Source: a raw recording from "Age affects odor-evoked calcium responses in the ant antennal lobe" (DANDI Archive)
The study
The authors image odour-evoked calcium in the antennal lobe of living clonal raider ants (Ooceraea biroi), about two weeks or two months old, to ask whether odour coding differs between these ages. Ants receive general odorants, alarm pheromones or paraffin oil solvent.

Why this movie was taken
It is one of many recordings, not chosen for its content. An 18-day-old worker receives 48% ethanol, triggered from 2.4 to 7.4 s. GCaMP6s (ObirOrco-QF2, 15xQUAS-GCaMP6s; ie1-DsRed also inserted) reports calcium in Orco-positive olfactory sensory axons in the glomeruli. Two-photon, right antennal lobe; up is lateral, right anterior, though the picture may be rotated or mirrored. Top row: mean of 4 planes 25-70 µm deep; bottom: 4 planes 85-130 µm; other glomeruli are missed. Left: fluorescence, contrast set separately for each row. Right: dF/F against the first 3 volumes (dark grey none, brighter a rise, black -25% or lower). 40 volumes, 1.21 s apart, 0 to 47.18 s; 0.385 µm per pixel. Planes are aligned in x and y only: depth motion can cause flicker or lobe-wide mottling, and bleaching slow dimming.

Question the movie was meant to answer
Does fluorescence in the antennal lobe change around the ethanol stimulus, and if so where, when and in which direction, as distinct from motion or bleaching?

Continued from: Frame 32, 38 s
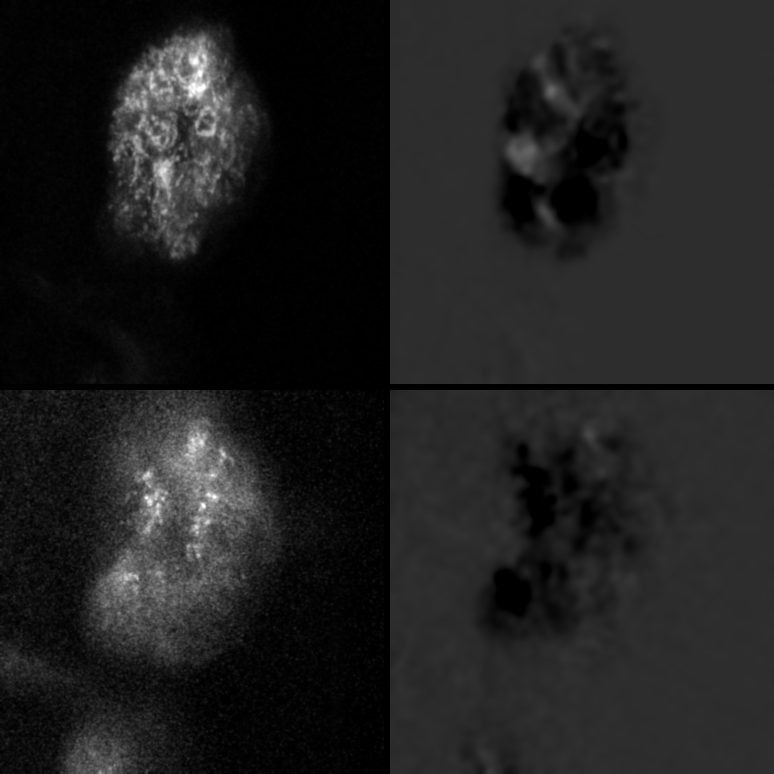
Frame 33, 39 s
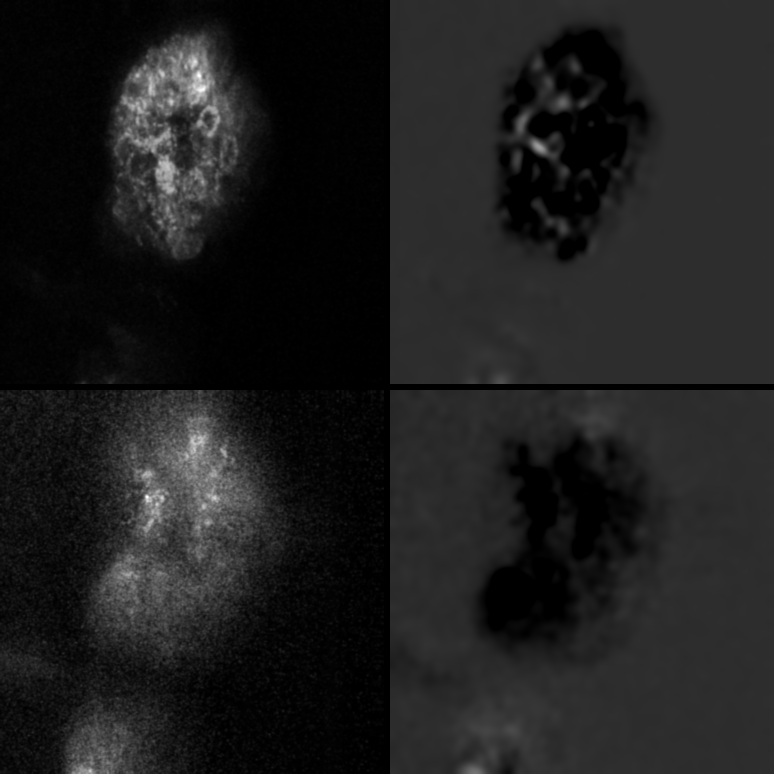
The sensory axons lose GCaMP6s signal at both depths within one volume, about 31 s after ethanol ended. This fourth abrupt drop is the most extensive so far, and the lobe has probably been jolted again. Superficial loss now reaches the lateral end and medial tip, leaving only thin, curved rises. The ring-within-a-ring profile gives way to larger, thin-walled outlines and a smooth rounded cap appears at the medial tip, as expected if different slices through glomerular rims have entered the planes. The rounded posterior patch breaks up again, so its rise still depends on position.

In the deep planes, both rows of puncta dim and the loss spreads from the protruding posterior terminals toward their anterior neighbours. The structure outside the lobe brightens there and appears faintly in the superficial planes, as it also did in the drops at 5 and 34 s. That suggests deeper tissue has risen into them, though tilt is possible. Silenced firing would not bring in new structures, and nothing here ties the drop to ethanol.

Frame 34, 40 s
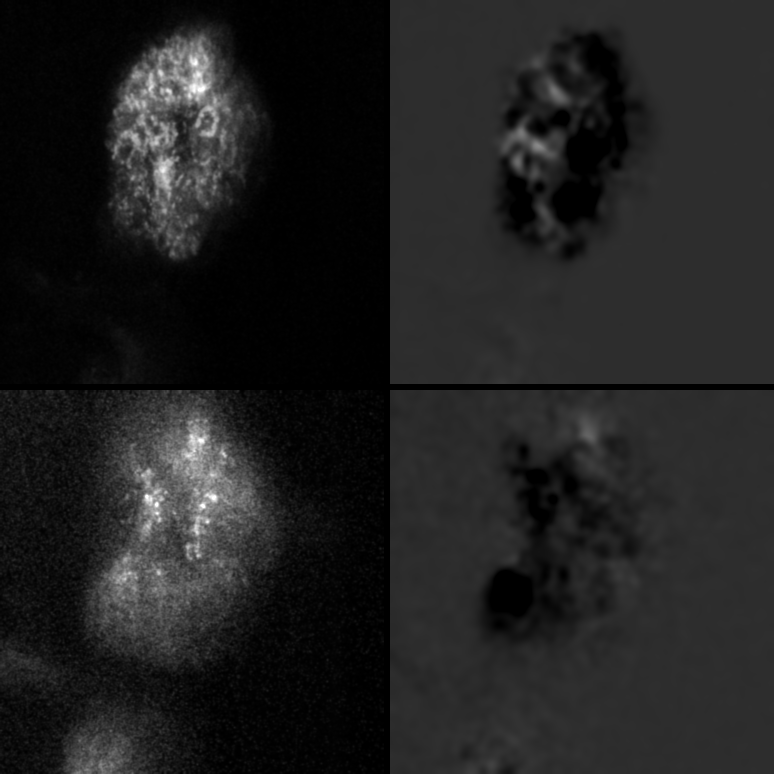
The sensory axons regain most of the GCaMP6s signal lost at 39 s within one volume, about 33 s after ethanol ended, so the fourth drop also looks like a brief displacement rather than silenced input. In the deep anterior band, the same chain of puncta with a small medial ring seen after the third drop returns as the loss there mostly clears. The structure outside the lobe loses its rise at the same time and no longer intrudes on the superficial planes, as expected if the tissue has moved back.

Superficial axons form small, granular rings again, the smooth medial cap disappears, and the posterior patch returns as a ring-marked rise. A weak rise at the deep lateral edge also reappears, as at 35 s; calcium entry is possible, but its recurrence with these rebounds favours position.

The protruding deep posterior terminals shrink to a compact, rounded loss, and the central and medial superficial losses persist, probably reflecting a residual depth offset plus some bleaching.

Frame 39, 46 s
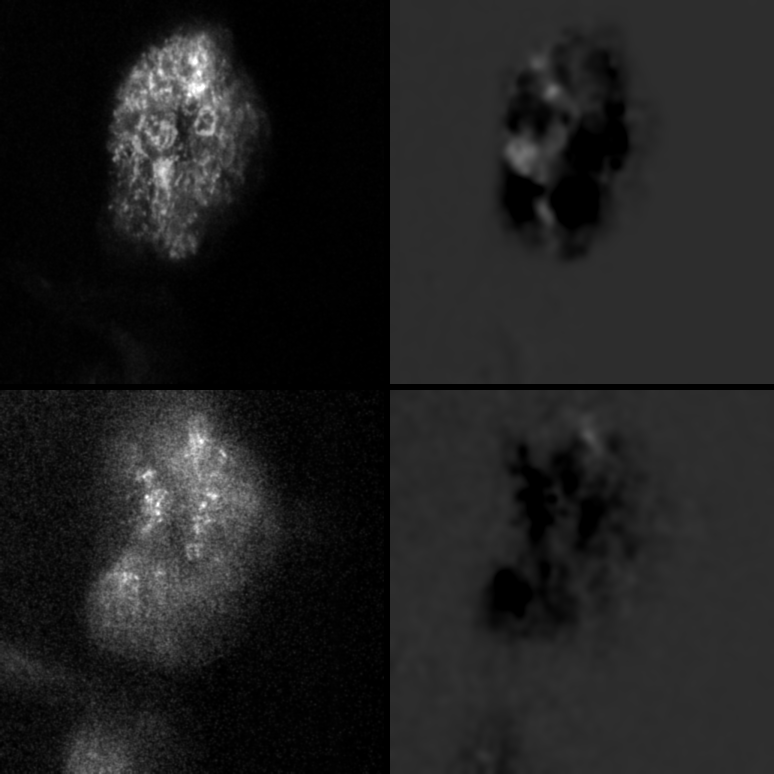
The superficial sensory axons finish rebounding from the fourth drop at 41 s, one volume after the deep ones, and then change little to 46 s. The third drop recovered in the same order. That could be a stereotyped movement, perhaps a muscle contraction or a haemolymph pressure pulse, but if shallow planes are scanned before deep ones, any movement ending mid-volume would give the same lag. Either is a better explanation than silenced and restored firing. The lateral losses ease, the ring-within-a-ring glomerulus reappears, and the posterior patch becomes a rounded rise again. At 44 s that patch briefly turns mottled, the lateral end dims and the structure outside the lobe brightens, a smaller displacement that reverses by 45 s.

Deep axons again dim along the anterior row as the superficial ones recover at 41 s, then hold. The central, medial and protruding posterior losses persist, consistent with a lasting depth offset plus some bleaching.

Nearly 39 s after ethanol ended, none of these later changes reproduces the smooth, several-volume rise seen from 6 to 12 s, which remains the only candidate odour response.

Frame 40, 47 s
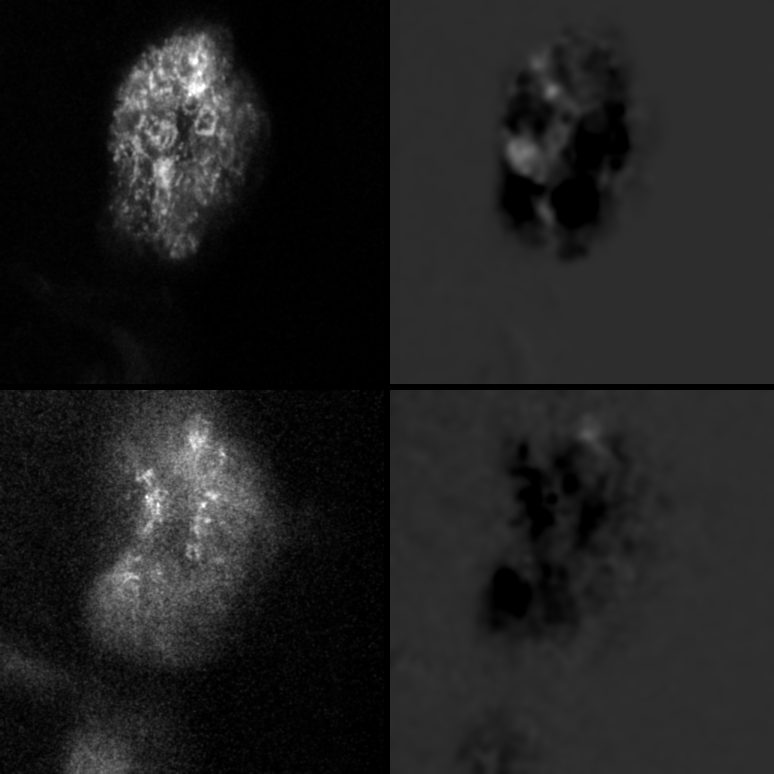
The sensory axons barely change in this last volume, nearly 40 s after ethanol ended, so the recording closes on the lasting pattern of losses rather than a return to baseline. In the superficial lobe, the central and medial losses, the rounded posterior rise and the ring-within-a-ring glomerulus all hold. In the deep planes, loss along the posterior row breaks up slightly and the small rise at the lateral edge becomes rounder, changes no larger than earlier flicker, while the protruding posterior terminals stay strongly reduced, about a third below baseline.

This incomplete recovery suits a lasting depth offset with some bleaching. Prolonged silencing of these receptor neurons could also hold terminals low, but nothing here requires it. Because the drop during ethanol resembles three later drops without odour, it is not convincing evidence of inhibition. The rise that followed it, at the lateral end and through the deeper lobe, has no later counterpart, so weak excitation by ethanol is plausible, though one trial with this much movement cannot establish it.

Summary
Odorant receptors with Orco convert odour at the antenna into spikes in olfactory sensory neurons, whose axons end in antennal-lobe glomeruli. Calcium entering these terminals drives transmitter release, and GCaMP6s reports that input. At 0 s the resting axons outlined superficial glomerular rings and deeper puncta. About 1.2 s after the trigger, at 4 s, signal fell unevenly at both depths, then recovered by 6 s with ethanol still on. It overshot: the lateral superficial end and deep axons, including the protruding posterior terminals, reached about 15% above baseline at 7 to 8 s and decayed to near or below it by 16 s. Similar abrupt falls came at 21, 34 and 39 s, without odour, each rebounding within one or two volumes as ring and puncta profiles rearranged. Brief shifts in depth explain the falls best. Beneath them, central, medial and deep posterior losses grew and persisted to 47 s, probably through slow drift and some bleaching, while one posterior superficial patch climbed to about 25%.

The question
The movie answers this partly. GCaMP6s signal falls across much of the lobe at 4 to 5 s; repeats at 21, 34 and 39 s, with rearranged axon profiles, make movement the likeliest cause. It then rises at the lateral end and through the deeper lobe, peaking as ethanol ends. Superficial rings hold still during this rise, no later rebound reproduces it, and tissue outside the lobe rises too rather than falling as a reversed shift would predict. Weak excitation is therefore plausible. A second ethanol trial in this ant gave a smaller rise, about 5%, at the same lateral end but none in the posterior terminals; one of two other ants given ethanol also showed a rise during the pulse. Without a solvent trial, odour cannot be separated from delivery. No glomerulus shows a decrease that tracks the pulse, and the lasting losses are too uneven for bleaching alone. Responses in unsampled glomeruli could be missed.

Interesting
1. The lobe repeatedly shifts and rebounds, and after the 34 and 39 s drops the deep axons recover one volume before the superficial ones. Muscle contraction or haemolymph pressure might move the brain this way, but scanning shallow planes before deep ones could create the lag. I am fairly confident of movement, not of its source. Faster volumes with simultaneous filming of the antennae and body could identify it.

2. The protruding deep posterior terminals rise with the lateral end, then lose their bright cluster, leaving a weak arc by 47 s. The rise may be ethanol-driven calcium; the later loss is more likely drift than suppression. Confidence is moderate for the first and low for any suppression. Repeated ethanol and solvent trials, with a calcium-insensitive label in the same axons, would test both.

3. Two medial superficial losses become rounded and glomerulus-sized by 31 s and persist, while nearby axons stay bright. They could mark glomeruli with high resting input that later falls. I think a depth offset is more probable. Finer depth sampling and no-odour recordings could separate these.

